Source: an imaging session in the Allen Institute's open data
# A drowsy visual cortex beats in time with the screen while its cells fall quiet

This mouse ran for most of ten minutes, sat almost motionless for thirty-five, and then ran again. Several stimuli were repeated along the way, so one piece of its primary visual cortex can be followed from a sprint to something close to dozing.

Two measures of the visual response moved in opposite directions. As the pupil narrowed, the excitatory cells fired less. Yet the mesh of axons and dendrites around them, the neuropil, pulsed two to three times more deeply with each flash of small spots on the screen. Under these flashes, the drowsy circuit made a larger common rhythm and less output. The aroused circuit had a surprise of its own: a few dozen cells that fired a burst when drifting stripes vanished.

## The circuit and the experiment

The cells lay a nominal 338 to 418 micrometres below the surface. That is roughly layer 4, where the visual thalamus delivers most of its input, although no anatomical marker confirmed the layer. Other work shows that excitatory cells here combine thalamic signals into selectivity for position and orientation, excite one another, and are held in check by local inhibitory cells.

In this four-month-old male, excitatory cells made the calcium indicator GCaMP6s, which brightens when a cell fires. A two-photon microscope of the Allen Institute's V1 Deep Dive project imaged six planes, each six times a second. Many cells showed in several planes, and the 1,225 outlines amount to about 613 distinct cells. "Activity" below means the summed size of calcium events that stood clear of the surrounding neuropil. It favours bursts and misses many single spikes.

The mouse was head-fixed, free to run, and had no task. It saw drifting stripes (gratings), either filling the screen or, in separate blocks, confined to a 30-degree patch, for two seconds in every three. It also saw scattered light and dark spots, photographs, a 30-second film repeated 30 times, and five minutes of grey.

The standard properties were present. Of all cells, 43% were tuned to full gratings (seen mostly while running), 18% to patch gratings (seen mostly at rest) and 32% to particular photographs. The spots revealed a receptive field, the part of the scene a cell responds to, in 21%. The film drove 74% at repeatable moments.

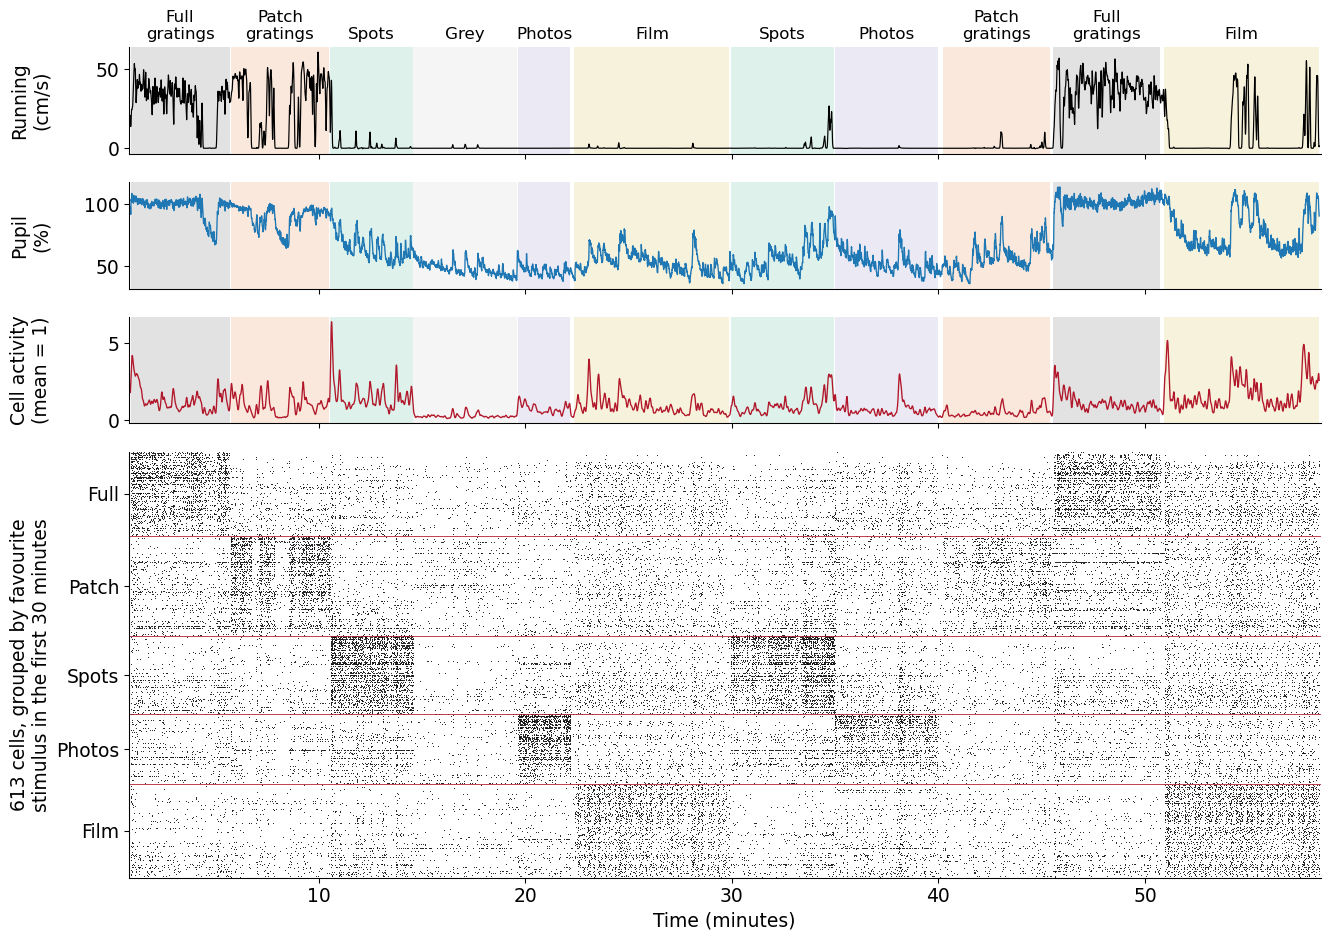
The upper traces show the course of the hour, with pupil diameter given as a percentage of its value during running. Through the long rest the pupil's median was 52%. In the quietest stretches the lids narrowed the eye opening to between a half and two-thirds. I call this drowsiness; nothing was recorded that could establish sleep.

The rest ended 0.6 seconds after the full gratings returned, and the mouse ran through 94% of that block. The gratings even paced it, at 40 cm/s late in each grating and 29 cm/s late in each gap. Stimulus and state are therefore entangled, and the comparisons below hold one of them steady wherever possible.

## 1. Cells fire rarely, and each kind of stimulus favours different cells

Each dot in the lower panel above is one clear calcium transient. The median cell produced 1.1 a minute, and nine cells in ten lay between 0.3 and 2.8. A typical transient raised fluorescence by 43% and fell by half in about 1.3 seconds. The largest one in a hundred exceeded 220%. In a typical second, 2% of the cells produced a transient, and the share never went much above 10%. During the grey screen, which fell in the rest period, the rate was a third of that during stimuli, and 49% of cells had no clear transient at all.

The active minority changed with the stimulus. Within a block, the busiest tenth of cells supplied 47 to 69% of the activity. Two blocks of the same kind recruited much the same cells, even when they were 45 minutes apart: the pattern of activity across cells correlated at 0.65 to 0.90. Blocks of different kinds correlated at only 0.02 to 0.32. The groups in the figure were formed from the first half hour, and they reappear in the second. Even the patch cells largely kept their identity (0.72), although the mouse mostly ran through one patch block and sat through the other. Responses overlapped, however: the film also drove four in five of the cells tuned to full gratings.

A likely explanation is that each cell sits well below threshold until its particular combination of inputs arrives. The stimulus then chooses which cells fire, and the animal's state mostly sets how much.

## 2. Drowsiness deepens the beat that spots evoke and shrinks the cells' output

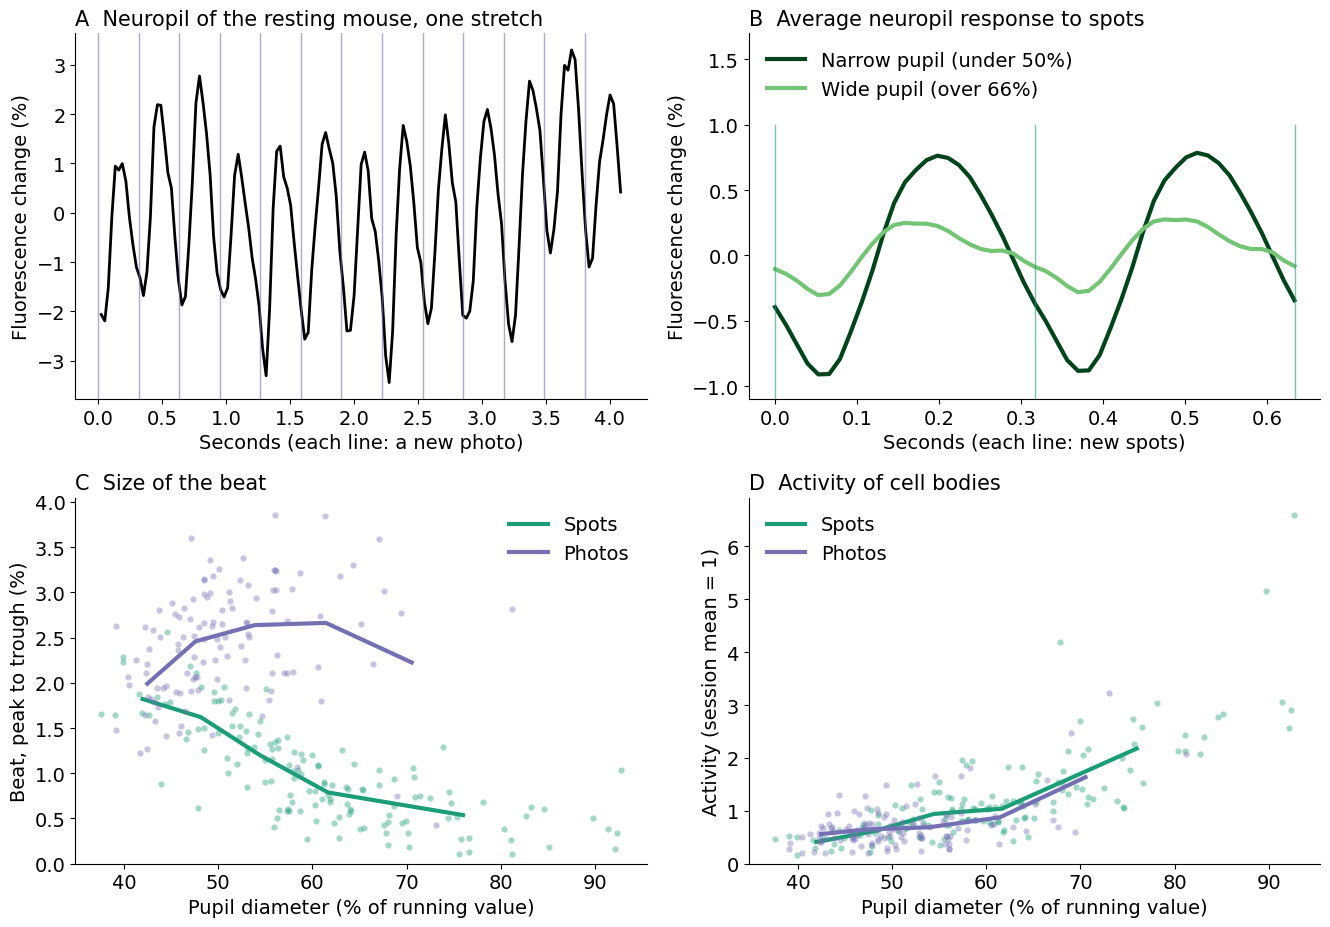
Spots and photographs changed 3.16 times a second, and the neuropil followed. Because the six planes were scanned in turn, together they resolve this rhythm, often cycle by cycle (panel A, a clear stretch). Fluorescence began to rise about 50 milliseconds after each photograph appeared and peaked near 200 milliseconds. It swung by 2.4% on average, in step across the whole field. Only 1.5% of cell bodies gave a clear event to the average photograph.

The spots tested the beat over a wide range of arousal. With the pupil above 66%, the beat measured 0.5%. With the pupil below 50%, it measured 1.7% (panels B and C). Over the same range, cell activity fell to a quarter (panel D), or to a little under half if small, doubtful events are counted too. Most wide-pupil stretches contained a fidget or a run. In the motionless mouse the beat doubled, from 0.9%, and activity fell to about a third.

Beat and pupil were inversely related in both spot blocks, with rank correlations of −0.56 and −0.85. Elapsed time does not explain it, since the pupil narrowed through the first block and widened through the second. Stray light from the screen would not depend on the pupil.

The drowsy neuropil was more rhythmic, but no brighter. Its average fluorescence rose and fell with the cells' activity (rank correlation 0.8) and was 6% lower with narrow pupils than with wide ones. The larger beat could thus reflect deeper lulls between flashes as well as larger volleys.

The drowsy cells had not stopped seeing. With a narrow pupil they kept 55% of their response to their best spot, but only 26% of their activity at other times. Drowsiness removed the background more than the best response.

The photographs did not follow the rule. They drove a large beat through nearly all of the rest, and it was somewhat smaller at the narrowest pupils (2.0%) than at intermediate ones (2.6%). This beat may be strongest in moderate drowsiness, or may simply fade as a block wears on. The one fidget during the photographs did fit the rule: the beat collapsed from 2.3% to 0.4% within seconds while cell activity rose fivefold.

Other work suggests a mechanism. Thalamic relay cells tend to fire steadily when the pupil is large and in bursts when it is small (Crombie and colleagues, 2024). Mouse visual cortex has a 3 to 5 Hz rhythm tied to the thalamus (Nestvogel and McCormick, 2022). Visual stimuli can evoke such a rhythm, and it makes cortical cells less responsive (Einstein and colleagues, 2017).

My guess is that the flashes happened to arrive near the natural pace of this loop. Each would release a synchronous volley followed by a pause, which is conspicuous in pooled axons and dendrites but poor at sustaining firing. The grey screen offers little support. There the neuropil's fluctuations at 1 to 4 Hz were 2.5 times larger with the narrowest pupils than in the few seconds with moderately open ones, but nearly all the extra lay below 2 Hz, slower than the flashes. Only one flash rate was used and the thalamus was not recorded, so neither resonance nor its source was tested.

## 3. Waking and running each strengthen the film's representation

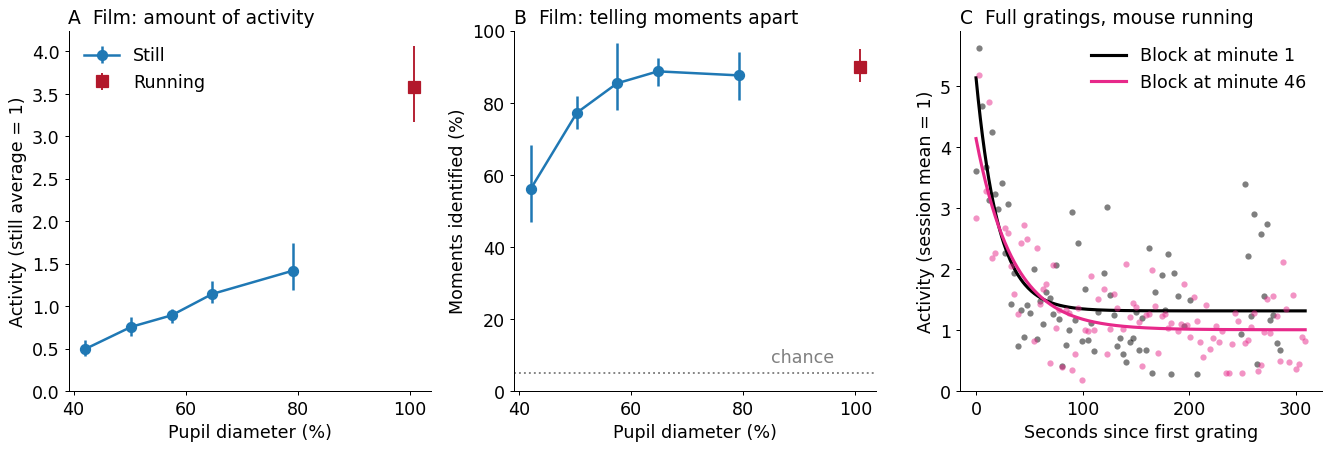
The film shows what the changes of state did to the message. Take activity in the still mouse as 1, always comparing the same moments of the film. Activity was then 0.5 with the narrowest pupils, 1.4 with wide pupils in a still mouse, and 3.6 during running (panel A). That is a sevenfold range, or threefold if doubtful events are included. Running raised activity in 86% of the film-driven cells.

The pattern across cells in a single half second was usually enough to identify the moment of the film, to within half a second, by comparison with the other showings (panel B). Chance is 5%. The pattern was right 56% of the time with the narrowest pupils, 88% in a still mouse with a pupil above 60%, and 90% during running. Gaze did not explain the gap, which remained when the eye was near its usual position.

The plateau largely reflects having six hundred cells to read. Random groups of 60 cells were right 22% of the time in drowsiness, 42% in quiet wakefulness and 55% during running. Running thus nearly tripled activity again and made small groups of cells more informative. Runs during the film were brief, so they may overstate the effect of sustained running.

Running is known to amplify visual responses in this area (Niell and Stryker, 2010). One proposal is that it releases excitatory cells from inhibition, but the main inhibitory classes also become more active when a running mouse views a stimulus (Pakan and colleagues, 2016). My guess is that both waking and running lift more cells past threshold at their preferred moments. Narrow pupils and lowered lids also let less light reach the retina, which may account for some of the drowsy loss.

The pupil was not a complete guide. In pauses just after the early runs it was still at 76%, yet the cells answered the patch only about half as strongly as in later drowsiness. The eye had shifted in those pauses, so the patch may simply have missed its cells. The film produced no comparable collapse after runs.

## 4. Responses to full gratings lose two-thirds of their strength in the first minute

The cells answered the first full gratings of a block far more strongly than the later ones (panel C above). In the running mouse, responses in the first 30 seconds were 2.7 times the level after the first minute. When the block returned 45 minutes later, the ratio was 3.1. The declines had time constants of about 21 and 35 seconds. The share of cells responding to a grating halved, from 16% to 8%, and three-quarters of the tuned cells weakened. Responses to the patch faded much less, with ratios of 1.5 while running and 1.3 at rest.

The mouse was not slowing down. Its early and late speeds were 37 and 35 cm/s in the first full-grating block, and 33 and 40 cm/s in the second. Pupil diameter changed by less than 3%. The particular gratings that happened to come first did not explain the decline either.

The loss was not measurably specific to the preceding orientation. A grating that followed one of the same orientation evoked no less than one that followed the perpendicular. Over the hour little was lost: the settled response was 22% lower in the second block, and 88% of well-tuned cells kept their preferred orientation to within 30 degrees, against 50% by chance.

In the upper layers, some excitatory cells weaken during a sustained grating, partly through inhibition from parvalbumin cells, while as many strengthen, with time constants of three to four seconds (Heintz and colleagues, 2022). The decline here is several times slower and builds up across different gratings. It could be a slow depression of shared inputs.

It could also be a fading surge of alertness that speed and an already wide pupil fail to show. Two observations favour some role for state. The second block began together with a run. And when the mouse resumed running after a 40-second pause in the first block, responses rebounded about 1.6-fold, although the gratings had never stopped.

## 5. Enlarging a grating changes which cells fire

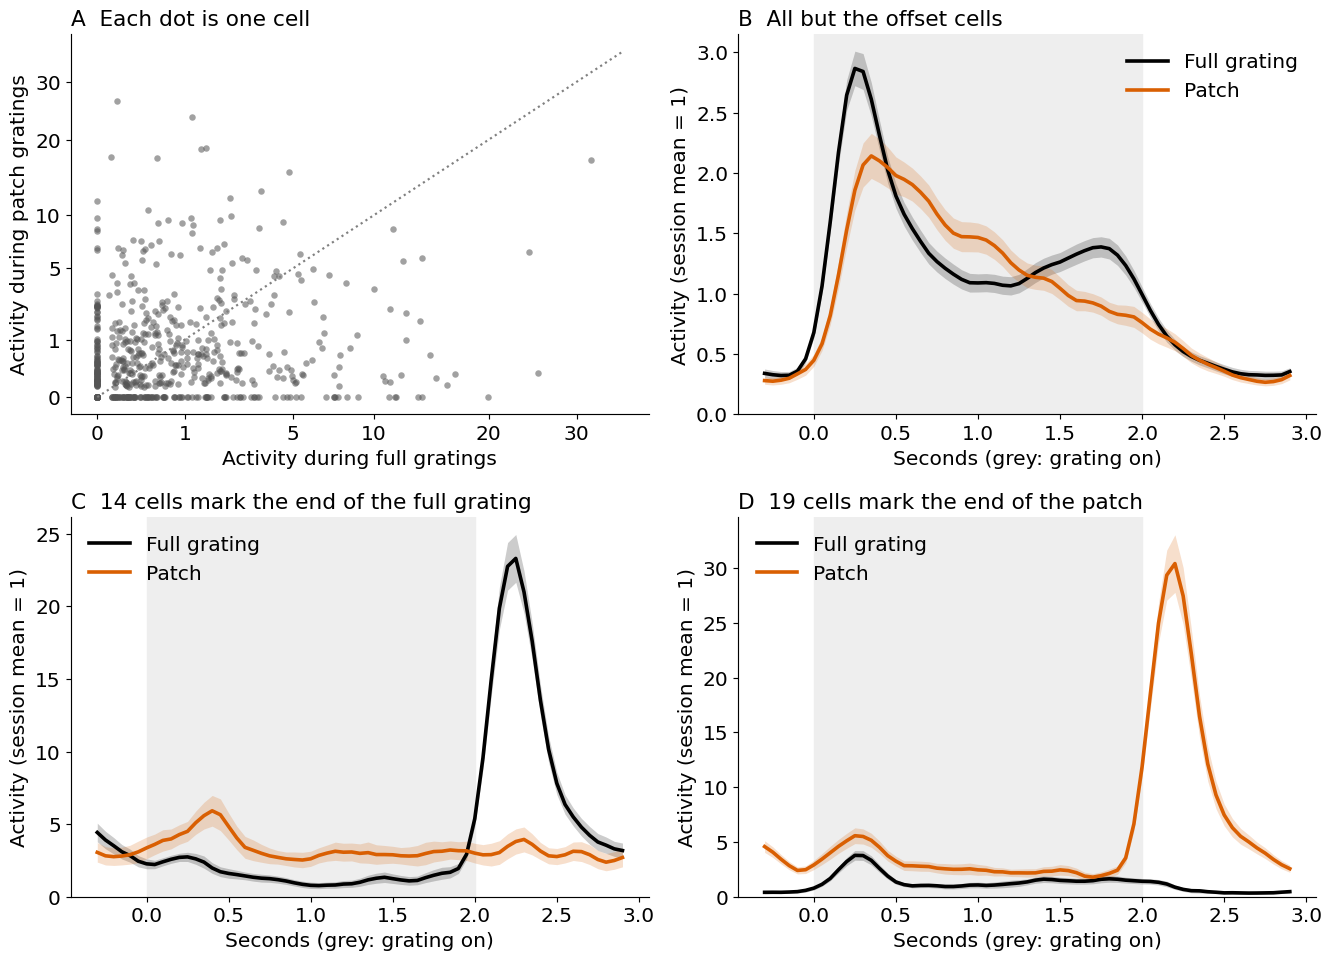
Large stimuli commonly suppress cells in visual cortex, an effect called surround suppression. Here the population total concealed it. In the running mouse, the full grating and the patch evoked almost the same mean activity, within 3%, although the full grating led early in a block and the patch later.

They did so through different cells (panel A). A cell's activity with one size barely predicted its activity with the other, with a correlation of 0.13. Separate sets of trials at the same size correlated at nearly 0.9. Among the 319 more active cells, 34% fired over three times as much for the patch, and 40% over three times as much for the full grating.

Position accounts for part of this, because the patch seems to have sat somewhat off the centre of the local receptive fields. The few dozen cells with fields mapped inside it were about 1.4 times as active with the patch as with the full grating, and those near its centre at least twice as active, which is surround suppression proper. Cells whose fields lay outside slightly favoured the full grating. Even among the cells inside, however, the two sizes correlated at only about 0.27.

Timing differed too (panel B). The full grating produced a sharp volley, and activity in the second half second fell to 59% of that in the first. With the patch it stayed at 98% and declined only later. This is what one would expect if a large stimulus first excites the circuit and then recruits inhibition from a wide area. Somatostatin-expressing inhibitory cells provide such inhibition in the upper layers (Adesnik and colleagues, 2012). Here it could equally be inherited from the thalamus or retina.

## 6. About forty cells announce that a grating has ended

Forty cells (26 to 48 by other criteria), 6.5% of the population, fired in a burst that peaked about a quarter of a second after a grating disappeared. Each did so on roughly a third of running trials. The property lasted. Cells picked out in the first full-grating block were, 45 minutes later, 15 times more active just after a grating than during it. The 21 cells that marked the end of the full grating supplied 55% of all activity at that moment. The film also drove about 70% of these offset cells.

Most were particular about what had ended. Fourteen marked only the full grating (panel C), nineteen only the patch (panel D), and seven both. None showed clear tuning for the orientation that had vanished. The full-grating group did respond about twice as strongly after fine stripes as after coarse ones.

The mouse tended to slow when a full grating ended, but these were not braking signals. The bursts were as large on trials when it sped up, and the end of the patch did not change its average speed. The bursts did depend on state: after the patch they were at most a fifth as large in the still mouse as in the running one.

The obvious mechanism is rebound. Gratings of any orientation would inhibit these cells, which would overshoot on release, explaining the lack of tuning.

The evidence fits only the full-grating group, whose activity during gratings was about a third of that on blank trials. Just five cells in the whole population were convincingly suppressed individually, three of them offset cells; with eight blank trials per size, that count is probably too low. The patch group was, if anything, more active during the patch than on blanks. Offset cells might instead receive a ready-made signal from the thalamus. Their response weakened by only 15 to 24% while the response to the full grating itself lost two-thirds, which suggests that the two are not controlled by the same adapting input.

## What this hour shows

In this one mouse, different stimuli favoured different, overlapping groups of cells in the middle depths of visual cortex, down to the size of a grating and the moment it ended. Those groups were largely stable over the hour. Their output was not: it varied severalfold with arousal and, for full gratings, with the time since a block began.

The neuropil's average brightness followed that output, but its rhythm could be a poor guide. The spots drew their largest beat from the neuropil just when the cells were firing least. Whether a thalamic loop makes that beat remains open, and settling it would take several flash rates and a recording from the thalamus itself.

